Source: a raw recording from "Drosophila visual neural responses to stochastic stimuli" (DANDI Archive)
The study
The authors manipulate ion channel expression in single cell types of the fly's motion-detection circuit and ask how the timing of the inputs to the direction-selective T4 and T5 cells relates to the speed tuning of motion detection. Mi1 is an excitatory medulla input to T4.

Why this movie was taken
It is one of many recordings, from control and manipulated flies, made to measure visual responses of individual cell types; it was not chosen for what it shows and may be uneventful. A living female Drosophila expressing a dominant-negative eag potassium channel in Mi1 is imaged in the optic lobe by two-photon microscopy (930 nm). Mi1 neurons carry GCaMP6f (grey, brighter when calcium rises). One panel. The session used visual stimuli, but what was shown during this clip, and when, is not stored. The clip is an excerpt (raw frames 5689-6468 of 10105), 4 raw frames averaged per movie frame, about 0.31 s apart, 0-59.69 s assuming 13 Hz (the file also says 3 Hz, taken as an error). Contrast is fixed, with 1 px smoothing. Frames appear already motion-corrected, so black margins or jumps may occur; no bleaching correction. Horizontal stripes or uniform flicker are probably stray stimulus light. Scale and orientation unknown.

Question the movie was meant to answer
Does fluorescence in the Mi1 neurons change over the minute, and if so where, when and how quickly?

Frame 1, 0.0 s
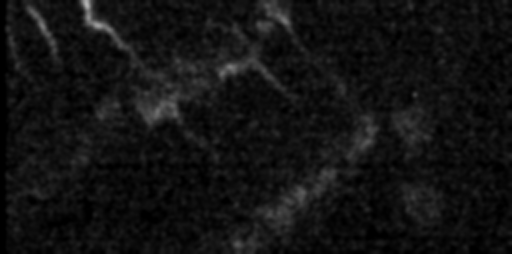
Mi1 neurons are columnar cells of the fly's medulla, one per column and so one per point in visual space. From other work, each receives its main input from the lamina neuron L1 and depolarises when its point brightens (PMC13211874). Its dendrites arborise in layers M1 and M5 (PMC7655108), and its axon continues to M9/10, where it releases acetylcholine onto T4 dendrites. T4 compares this input with others arriving at different times, so Mi1's response kinetics should help set speed tuning. Here Mi1 expresses a dominant-negative eag subunit, expected to weaken a voltage-gated potassium current that helps repolarise the membrane, which could prolong or reshape the calcium response. GCaMP6f reports that calcium, more slowly than voltage itself.

At the start, the Mi1 processes are dim but traceable. The two rounded patches are most likely Mi1 cell bodies in the medulla cortex: a control fly from the same study shows ring-like cell bodies in the same place, beside a similar band. That makes the nearby band M1 and the row of arbors M5, with thin neurites joining them. The kinked neurites leaving M5 on the other side are axons heading for M9/10, which lies outside the view, so the synapses onto T4 are not imaged. A brighter neurite may simply hold more indicator or lie better in focus, so this frame sets a baseline.

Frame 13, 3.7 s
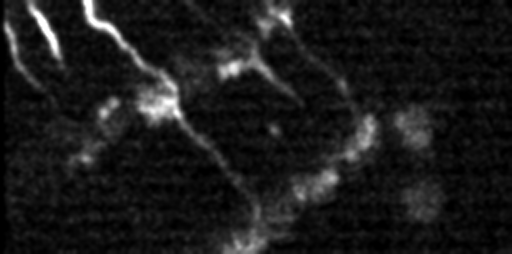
Mi1 neurons are changing their calcium within fractions of a second, and neighbouring columns do so at different times. Several arbors brighten by 0.6 s, about doubling, and fade together by 1.2 s. The central neuron then brightens by 1.8 s along its axon, its M5 arbor and the neurite toward M1, and stays bright to 3.7 s. The arbor beside it rises too but has faded by 3.1 s, before recovering as the outer columns join in at 3.7 s.

This mismatch fits local depolarisation, probably as each column's point in space brightens, better than a whole-field light change, though small focus shifts may contribute. The cell bodies take part: the larger one rises and falls with the neighbouring arbor, at 0.6 s, 2.2 s and 3.7 s, while the smaller one rises with the central neuron, so each probably belongs to that column. The central neuron now links its M5 arbor to the M1 band, the two layers where Mi1 gathers its input, so this is calcium on the receiving side of the cell. Its sustained signal could reflect weakened eag current, but repeated stimulation or slow GCaMP6f decay would look similar.

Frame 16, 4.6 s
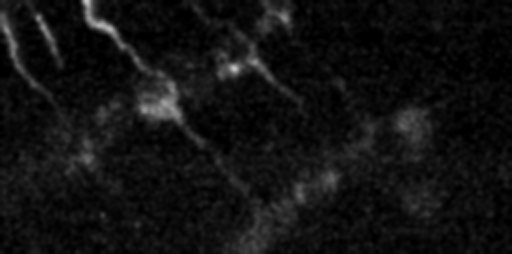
The Mi1 neurons are now clearing calcium, most likely because their membranes are repolarising, voltage-gated calcium channels are closing, and pumps and buffers are removing what entered. The central neuron dims by about 40% over 0.9 s along its axon, M5 arbor and the neurite toward M1, and the arbor beside it loses about the same share, so these two columns fall together. The M1 band fades with them, most strongly at the end belonging to the outer column, which nearly vanishes. The larger cell body first rises slightly and then falls less, as expected of a large compartment with slow calcium.

The stimulus may be changing: the fine stripes of stray light seen since the start weaken by 4.6 s and the background darkens slightly, so the shared fall could follow loss of visual drive. A small focus shift may add to it, as by 4.3 s a flanking neurite can be traced further toward its arbor. The decline shows that weakened eag current does not lock these cells in a high-calcium state; other potassium currents probably still repolarise them. Whether recovery is slowed cannot be judged from one fall.

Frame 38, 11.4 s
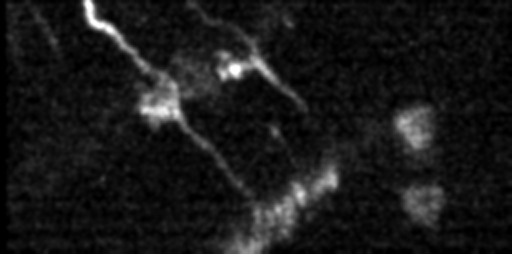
Different Mi1 columns dominate in turn, and the handovers coincide with changes in the stray stimulus light, so this is probably visual drive more than a drifting focal plane. While the fine stripes are absent, from 4.6 to about 9.2 s, the central neuron stays dim and the outer and flanking columns are relatively bright. At 8.0-8.3 s many columns brighten together, then fade by 8.9 s, as in a shared response. The stripes return at 9.5 s. Within a second the central neuron triples in brightness along its axon, M5 arbor and neurite to M1, while the outer column loses about half its signal and almost disappears.

The cell bodies follow more slowly. The central arbor is near its peak by 10.5 s, while both cell bodies keep climbing to 11.4 s; a soma's large volume and distance from the dendrites would delay its calcium in this way. The larger one follows the neighbouring column, whose arbor also strengthens. A shift in depth may still exaggerate the swap, but opposite changes that begin with the stripes fit column-specific visual drive, as expected if each Mi1 reads its own point in space. An eag effect cannot be read from them.

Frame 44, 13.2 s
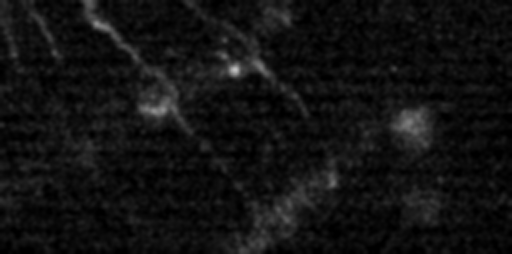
Mi1 neurons in several columns now rise and fall together, which suggests a shared calcium signal. Through 12.0 s the central neuron, its neighbour and the M1 band stay bright. All lose about 40% by 12.3 s, partly recover at 12.6 s, then fall sharply by 13.2 s. At 12.3 s the same neurite can still be traced from M5 arbor to M1, so a lost focal plane explains that dip poorly. A common drop in depolarising drive could produce it, with calcium falling quickly once entry slows. The stray light keeps its fine stripes and hardly changes in mean level here, so the drive need not be a whole-field brightness change; the columns may simply be seeing similar local contrast.

The larger cell body dips much less at 12.3 s and declines more smoothly to 13.2 s, consistent with slow somatic calcium, and the smaller one fades steadily over the same interval. One flanking column brightens sharply at 12.6 s, well above its level in the earlier plateau, so the columns are not fully locked together. If the dip is calcium, these eag-impaired cells can still recover within about 0.3 s, but whether that is slower than normal needs controls.

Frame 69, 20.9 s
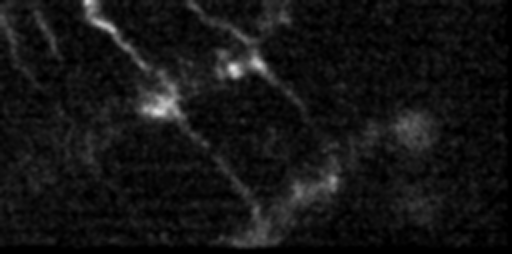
Mi1 neurons switch between two patterns of activity here as the stimulus light switches. At 14.5-14.8 s the outer column, its end of the M1 band and the neighbouring column are bright while the central neuron is already declining. About then the fine stripes give way to a diffuse haze that changes from frame to frame, and nearly all columns begin to brighten and dim together. They fall to a minimum at 15.4-15.7 s, jump at 16.0 s, drop at 16.3 s, jump again at 16.6 s and fade by 17.2 s, with another shared peak at 18.8 s. At 16.9 s the haze drops first, while the arbors are still bright, and the cells dim one frame later, the order expected of ON neurons losing light.

The stripes return at 19.7 s. By 20.0 s the central and neighbouring neurons have doubled and the outer column is fading, the same change of dominant columns that accompanied the stripes at 9.5 s. That repetition favours visual drive over random refocusing. The larger cell body recovers more slowly with its column. Shared flicker of calcium within 0.3 s again shows no lasting high-calcium state, but cannot isolate an eag effect.

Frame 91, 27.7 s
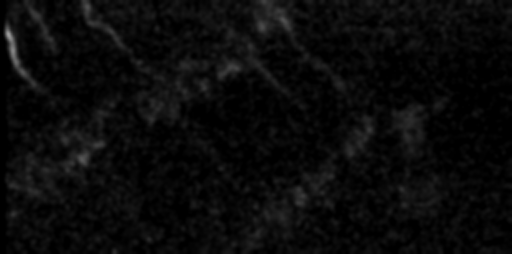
Mi1 neurons in many columns share strong calcium rises here, after a slow decline. The central arbor fades by 22.2 s while the neighbouring arbor stays bright, and all are low by 24.3 s. At 24.6 s every column jumps at once: the central and neighbouring arbors more than double within one frame and one flanking column keeps climbing. The fine stripes disappear at 24.9 s, and the central neuron then weakens as the outer and flanking columns take over.

From 25.5 s the columns move together with the haze. It darkens at 25.8 s and the arbors dim; it brightens strongly at 26.2 s and they rise, then climb further by 26.5 s in axons, M5 arbors and M1. That fits a common ON depolarisation opening calcium channels throughout each cell's dendrites. Calcium spreading down the axons would promote acetylcholine release onto T4, beyond the view.

By 27.4-27.7 s the haze falls to its lowest level in this interval and nearly everything dims, though several neurites and the larger cell body remain traceable. Loss of light is therefore a better explanation than lost focus. Recovery within about 1.2 s again shows no lasting high-calcium state, but cannot isolate an eag effect.

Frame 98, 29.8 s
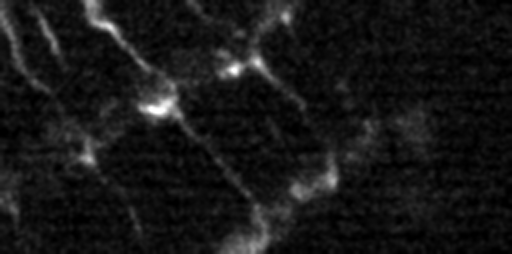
Mi1 neurons respond to returning light, then the central columns take over as the stimulus changes. The haze rises at 28.0 s from its low, and by 28.3 s axons, several M5 arbors, the outer column and the M1 band brighten together in a similar view. A delay of about one frame suits an ON signal relayed through L1, with calcium entering within about 0.3 s.

The outer arbor then holds steady while one flanking column, bright throughout, can be followed from its axon through its M5 arbor toward M1. The central and neighbouring arbors dip by 29.5 s, when the fine stripes return, and brighten strongly by 29.8 s. The rise soon after the stripes begin repeats what happened at 9.5 and 19.7 s, so visual drive probably dominates, although sharper arbors leave room for some refocusing.

By 29.8 s the M1 band resolves into separate compact arbors, one continuous with the central neurite and another roughly in line with its neighbour's. This supports one Mi1 input arbor per column, preserving the visual map that the cells pass on to T4. An eag effect still cannot be separated.

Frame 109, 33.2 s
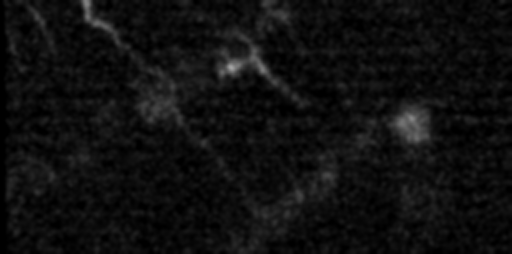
Mi1 neurons undergo further brief calcium rises and falls, partly shared and partly private to a column. The central neuron and M1 band dim by 30.5 s, brighten by 30.8-31.4 s and dim again by 31.7-32.0 s, in a similar view. The neighbour follows with a smaller dip, so the two columns share some drive.

A flanking neuron acts on its own. Its axon and its curled M5 arbor brighten together from 30.5 to 31.4 s, then both fall by about half within 0.6 s, which looks like one cell's transient: the arbor appears because its calcium rises. At 32.3 s the neighbouring column peaks, and the larger cell body climbs with it but peaks a frame later, at 32.6 s, the slow response expected if it is that column's soma.

Between 32.9 and 33.2 s every column falls by about a third or more, the central neuron most. The image edge shifts by a pixel or two at the same time, so movement may contribute. Still, the neighbouring arbor keeps its shape, and a common loss of drive is a good explanation. Movement means this fall cannot measure recovery with weakened eag current.

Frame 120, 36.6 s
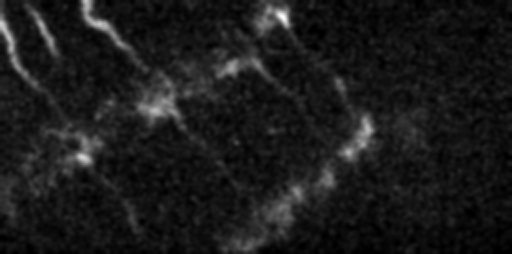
Mi1 neurons in at least five columns share a strong calcium rise at the end of this interval, after a smaller rise confined to one column. By 34.5 s the central neuron roughly doubles along its axon and M5 arbor and the M1 band brightens modestly, while the neighbour's arbor stays dim. That is probably column-specific drive. By 35.1 s the central signal halves, just as the fine stripes disappear and the background light dims to about half, so calcium probably falls because visual drive ends.

From 35.1 to 36.3 s a flanking axon and its M5 arbor brighten together while the other columns stay low, most simply one neuron's own response. The haze then recovers at 36.3 s and is strong by 36.6 s, when axons, M5 arbors and M1 all brighten together, most by two- to threefold, in 0.3 s. Light rising first and calcium in every column following fits ON depolarisation relayed through L1. Calcium spreading into the axons would promote acetylcholine release at the unseen M9/10 outputs. The view is not perfectly fixed, so the size of the rise is uncertain and an eag effect cannot be measured.

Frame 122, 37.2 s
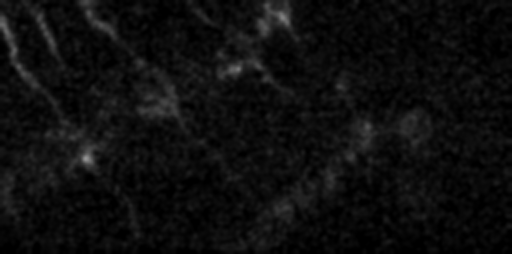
Mi1 neurons lose calcium together, most likely because the light that drove them has gone. The columns stay bright through 36.9 s, when the neighbouring and outer M5 arbors even strengthen, then axons, arbors and the M1 band dim by roughly half within about 0.3 s. Several neurites and arbors remain traceable, so lost focus alone fits poorly. The diffuse haze drops first, to less than half by 36.9 s, one frame before the cells. If the haze is leaked stimulus light, as its sudden changes across the whole view suggest, this is the order expected of ON cells: darkening lets L1 hyperpolarise Mi1 again, calcium entry stops, and the indicator follows.

The curled arbor and its axon fade with the rest, while the flanking M5 arbor keeps more of its signal than its own axon does.

The larger cell body dims as well but now shows a faint rim and darker centre, as expected where the nucleus excludes GCaMP6f. This supports the reading that these patches are Mi1 somata in the cortex, the nearby band is M1, and the imaged arbors are dendrites, with the M9/10 outputs onto T4 out of view.

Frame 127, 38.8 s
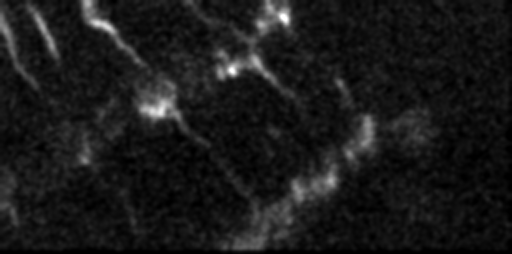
Mi1 neurons in several columns stay at low calcium for about a second, then share a steep rise as the light returns. From 37.2 to 38.2 s, arbors and the M1 band remain faint while some axons can still be followed, so lost focus alone does not explain the quiet phase, and the haze is low throughout. At 38.2 s the haze brightens over only part of the view; by 38.5 s it has spread over the rest and is clearly stronger. At that moment two arbors, a neurite and the band re-emerge weakly, and by 38.8 s axons, M5 arbors and M1 brighten two- to threefold in nearly the same positions, with the haze still high.

Light first, calcium about one frame later, repeats the order seen when the columns brightened at 36.6 s and, in reverse, when they dimmed at 37.2 s. It suits ON excitation relayed through L1, with a common depolarisation opening calcium channels along each cell.

The flanking arbor joins only weakly, gaining about a third, so its own drive may have been different or it may lie slightly out of plane. A rapid rise is not evidence about eag without control flies.

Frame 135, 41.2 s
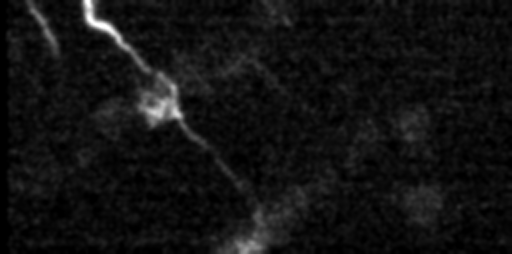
Mi1 neurons share one more brief calcium fall here, then a single column comes to dominate as the stimulus changes. At 39.4 s the haze peaks and the kinked neuron and the next column are both bright. The haze drops at 39.7 s, when the outer column already falls by a third, and by 40.0 s axons, M5 arbors and the M1 band in all columns dim together. Both M5-to-M1 neurites can still be followed and the larger cell body dims less, so reduced calcium entry as the light fell fits better than lost focus.

The fine stripes are back by 40.0 s, and the columns then diverge. The kinked neuron recovers from 40.3 s and brightens to 41.2 s along its axon, M5 arbor and path to M1. Its neighbour recovers only briefly and then falls, with most of the band, to less than half. The same column gained when the stripes returned at 9.5, 19.7 and 29.5 s, which argues for column-specific visual drive. The image edge also shifts a little, so some change of plane may add to it. The kinked neuron's main process runs past its M5 arbor, which branches off to one side, and on to a single spot in M1. An eag effect cannot be read from this divergence.

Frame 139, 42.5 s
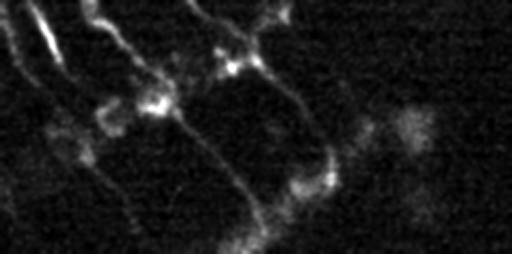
Mi1 neurons in several columns share another calcium rise, arriving at slightly different times. At 41.8 s a flanking neuron more than doubles in its axon and doubles in its curled M5 arbor, the two changing together as one cell. The kinked neuron rises in the same frame, and the next column's arbor doubles and keeps climbing to 42.5 s. The haze hardly changes while the fine stripes continue, so each column is probably reading its own local contrast. The cell bodies change little at first; by 42.5 s the larger one brightens after its column has risen, the slow behaviour of a soma.

The kinked neuron's M5 arbor gains more than its axon and is still bright at 42.5 s when the axon has dimmed. Calcium entering mainly where the cell receives synapses would do this, but earlier rises in this neuron were about equal in arbor and axon, so a small change of plane is as likely.

The plane probably does shift by 42.5 s, because the next column becomes traceable from its axon through M5 to a hooked arbor in M1. The size of the rise, and any eag effect, therefore cannot be measured.

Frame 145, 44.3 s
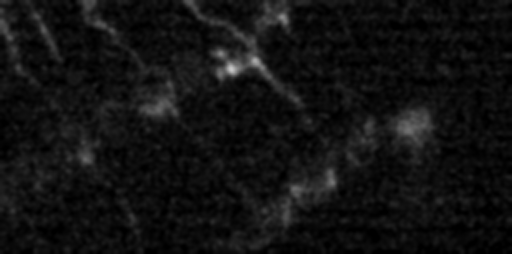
Mi1 neurons return to low calcium here, but at different times in neighbouring columns. The kinked neuron and the flanking neuron with the curled arbor lose about half their signal by 43.1 s. The column with the hooked M1 arbor holds its signal through 43.7 s, then dims by 44.0-44.3 s. The larger cell body follows this column, bright to 43.7 s and falling afterwards, which supports its being that neuron's soma. The kinked axon and both M5 arbors remain recognisable, so falling calcium, as depolarising drive ends sooner in some columns than others, is plausible. The fine stripes persist with a steady haze, so no whole-field darkening explains the fall. The kinked neuron rebounds at 43.4 s and falls again in the next frame, a brief private input or a one-frame movement.

The curled arbor does not share that rebound and neither does its own axon, as expected of a separate cell. The hooked column loses the lower part of its neurite by 44.0 s while its upper stretch stays traceable, so depth may also change. Because the columns should share the eag manipulation, their staggered decline more likely reflects local input or focus than weakened eag current.

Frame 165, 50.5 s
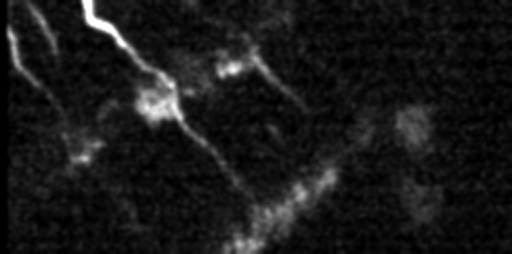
Mi1 neurons share calcium rises while the light flickers, and the kinked neuron takes over when the fine stripes return. After the stripes fade around 44.6 s, the haze brightens at 45.8 s and by 46.2 s the next column's M5 arbor has more than doubled, with the outer column and M1 band rising too. All then sink to a low by 47.4-48.0 s, while the haze is weak.

At 48.3 s the haze jumps to about twice its level and axons, arbors and nearly the whole M1 band brighten in the same frame. The kinked neuron still gains at 48.6 s, when the haze has already fallen, and all dim by 48.9-49.2 s. Calcium that rises with light and outlasts it by one frame fits an ON depolarisation followed by quick recovery, again without a lasting high-calcium state.

The stripes return at 49.8 s, and by 50.5 s the kinked neuron is intensely bright from its axon through its side arbor to M1, more than four times its 49.5 s level, while the outer column fades. Both cell bodies brighten more gradually. The same swap has followed each earlier return of the stripes, so drive specific to this column is the likely main cause. Some change of plane may add to it, and an eag effect cannot be measured.

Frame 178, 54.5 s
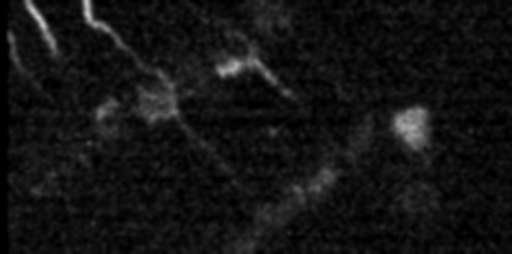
Mi1 neurons in neighbouring columns now change calcium on different schedules, most likely because each receives its own local drive. The kinked neuron stays bright to 51.7 s, dips at 52.0 and 52.9 s, rebounds to 53.8 s, then loses more than half its signal from axon to M1 neurite by 54.5 s. The next column instead falls by 50.8-51.1 s, recovers at 51.7 s, nearly disappears by 53.2 s and peaks at 53.8 s, together with the nearby end of the M1 band. The fine stripes continue with a steady haze, so these are not whole-field light changes. Since the kinked M5 arbor keeps its outline, falling calcium after depolarising drive ends is a reasonable reading of its last drop.

The larger cell body follows the next column's swings with a delay: it is still at its peak at 54.2 s, when that arbor has begun to fall. The smaller one changes more slowly and rises while the kinked neuron is active. Each is probably the soma of the column it follows, with calcium building and clearing more slowly than in the dendrites. A small drift in depth may contribute. Different timing among cells carrying the same manipulation does not reveal an eag effect.

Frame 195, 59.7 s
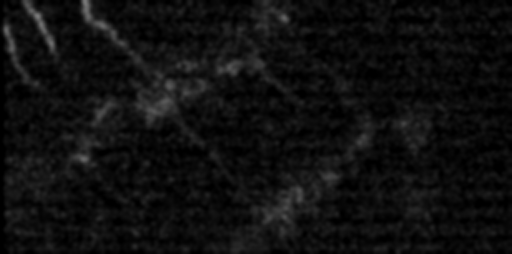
Mi1 neurons in several columns share calcium rises as the stimulus changes again, then a common fall. At 54.8-55.1 s the fine stripes fade, and by 55.1 s the kinked neuron's M5 arbor, the next column, the flanking and outer columns and the M1 band all brighten together. The kinked neuron then loses its lead and the outer column peaks at 56.9 s, the same change of dominant columns as when earlier stripes ended.

From 56.9 to 57.8 s axons, M5 arbors and M1 all dim by half or more while the haze weakens, and the outer arbor and neurite remain traceable, as expected if calcium clears when shared ON drive falls. Recovery at 58.2-58.8 s is partial. At 59.1 s the haze jumps, and at 59.4 s the kinked and flanking neurons surge one frame later; both fade by 59.7 s as stripes return.

Over the minute, Mi1 calcium repeatedly rises and falls within a second or less, without staying high. Its fast changes follow the stray light in the way ON cells should, and which columns lead alternates about every 5 s with the type of light. The effect of weakened eag current remains unresolved without measured stimulus timing and more flies.

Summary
Mi1 neurons carry brightness-increase (ON) signals, one cell per column, across the medulla to T4. From other work, their dendrites lie in M1 and M5 (PMC7655108), light onset raises their calcium and light offset returns it to baseline (PMC13211874), and acetylcholine released in M9/10 excites T4. The view shows M1, M5 and two cell bodies; the outputs onto T4 are outside it.

Two processes shape the minute. First, many columns rise and fall together within 0.3-0.6 s, as at 16.0 s, 24.6 s, 26.2-26.5 s, 28.3 s, 36.6 s, 38.8 s and 48.3 s, with falls such as 37.2 and 57.8 s. These often follow the stray light: brighter haze is accompanied by higher calcium in the same and the next frame, as expected of ON cells. Second, the light alternates about every 5 s between steady fine stripes and a flickering haze. In all six striped periods the kinked central neuron gains on the outer column, and in the flicker periods the outer column gains. Columns are also less synchronised during stripes. This regular exchange points to column-specific visual drive; some movement or depth change is present, as near 33 s and 42.5 s, but does not explain the schedule. The cell bodies follow their columns more slowly.

No cell stays locked at high calcium, so reduced eag current does not abolish recovery.

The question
Yes. Mi1 fluorescence changes in axons, M5 arbors, the M1 band and cell bodies, with changes of two- to threefold in 0.3 s, near the limit set by frame averaging and GCaMP6f. Within a column, M5 and M1 change together (correlation about 0.95), while the larger cell body is smoothed by roughly 0.4 s. Haze and overall Mi1 signal correlate at about 0.5 with no delay and with one frame's delay, but only weakly if the cells are taken one frame before the light. The striped periods run roughly 0-4, 9.5-14.8, 19.7-24.6, 29.5-34.5, 39.7-44.5 and 49.8-54.8 s. There is no consistent downward trend across columns over the minute. The control fly shows a similar relation to the haze at this sampling, so no slowing by reduced eag is apparent here, but one control and 0.31 s frames cannot exclude it. Movement and some saturated pixels make exact amplitudes uncertain.

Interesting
1. Which columns lead depends on the type of light. The kinked neuron about doubles its average signal in striped periods compared with flicker periods, while the outer column falls by about a third. Local contrast, or inhibition from neighbouring columns, could do this. Confidence is moderate, because stimulus-locked movement could mimic it. A calcium-insensitive red marker with mapped receptive fields would test it.

2. The rounded patches are Mi1 cell bodies. Both show rims and darker centres in several frames, and the control fly shows the same layout. The larger one follows the neighbouring column and the smaller one mainly the kinked neuron, with a delay. Confidence is high that they are cell bodies, and moderate for which column each belongs to. A z-stack would settle it.

3. Stray haze serves as a rough stimulus record. It leads calcium at 36.9-37.2 s, 38.2-38.8 s and 59.1-59.4 s, and the relation holds across the movie and in the control. Confidence is moderate, because out-of-focus fluorescence could add to the same-frame part but should not lead. Photodiode-timed flashes with faster frames, in many control and eag-impaired flies, could turn this into a measurement of onset and decay.

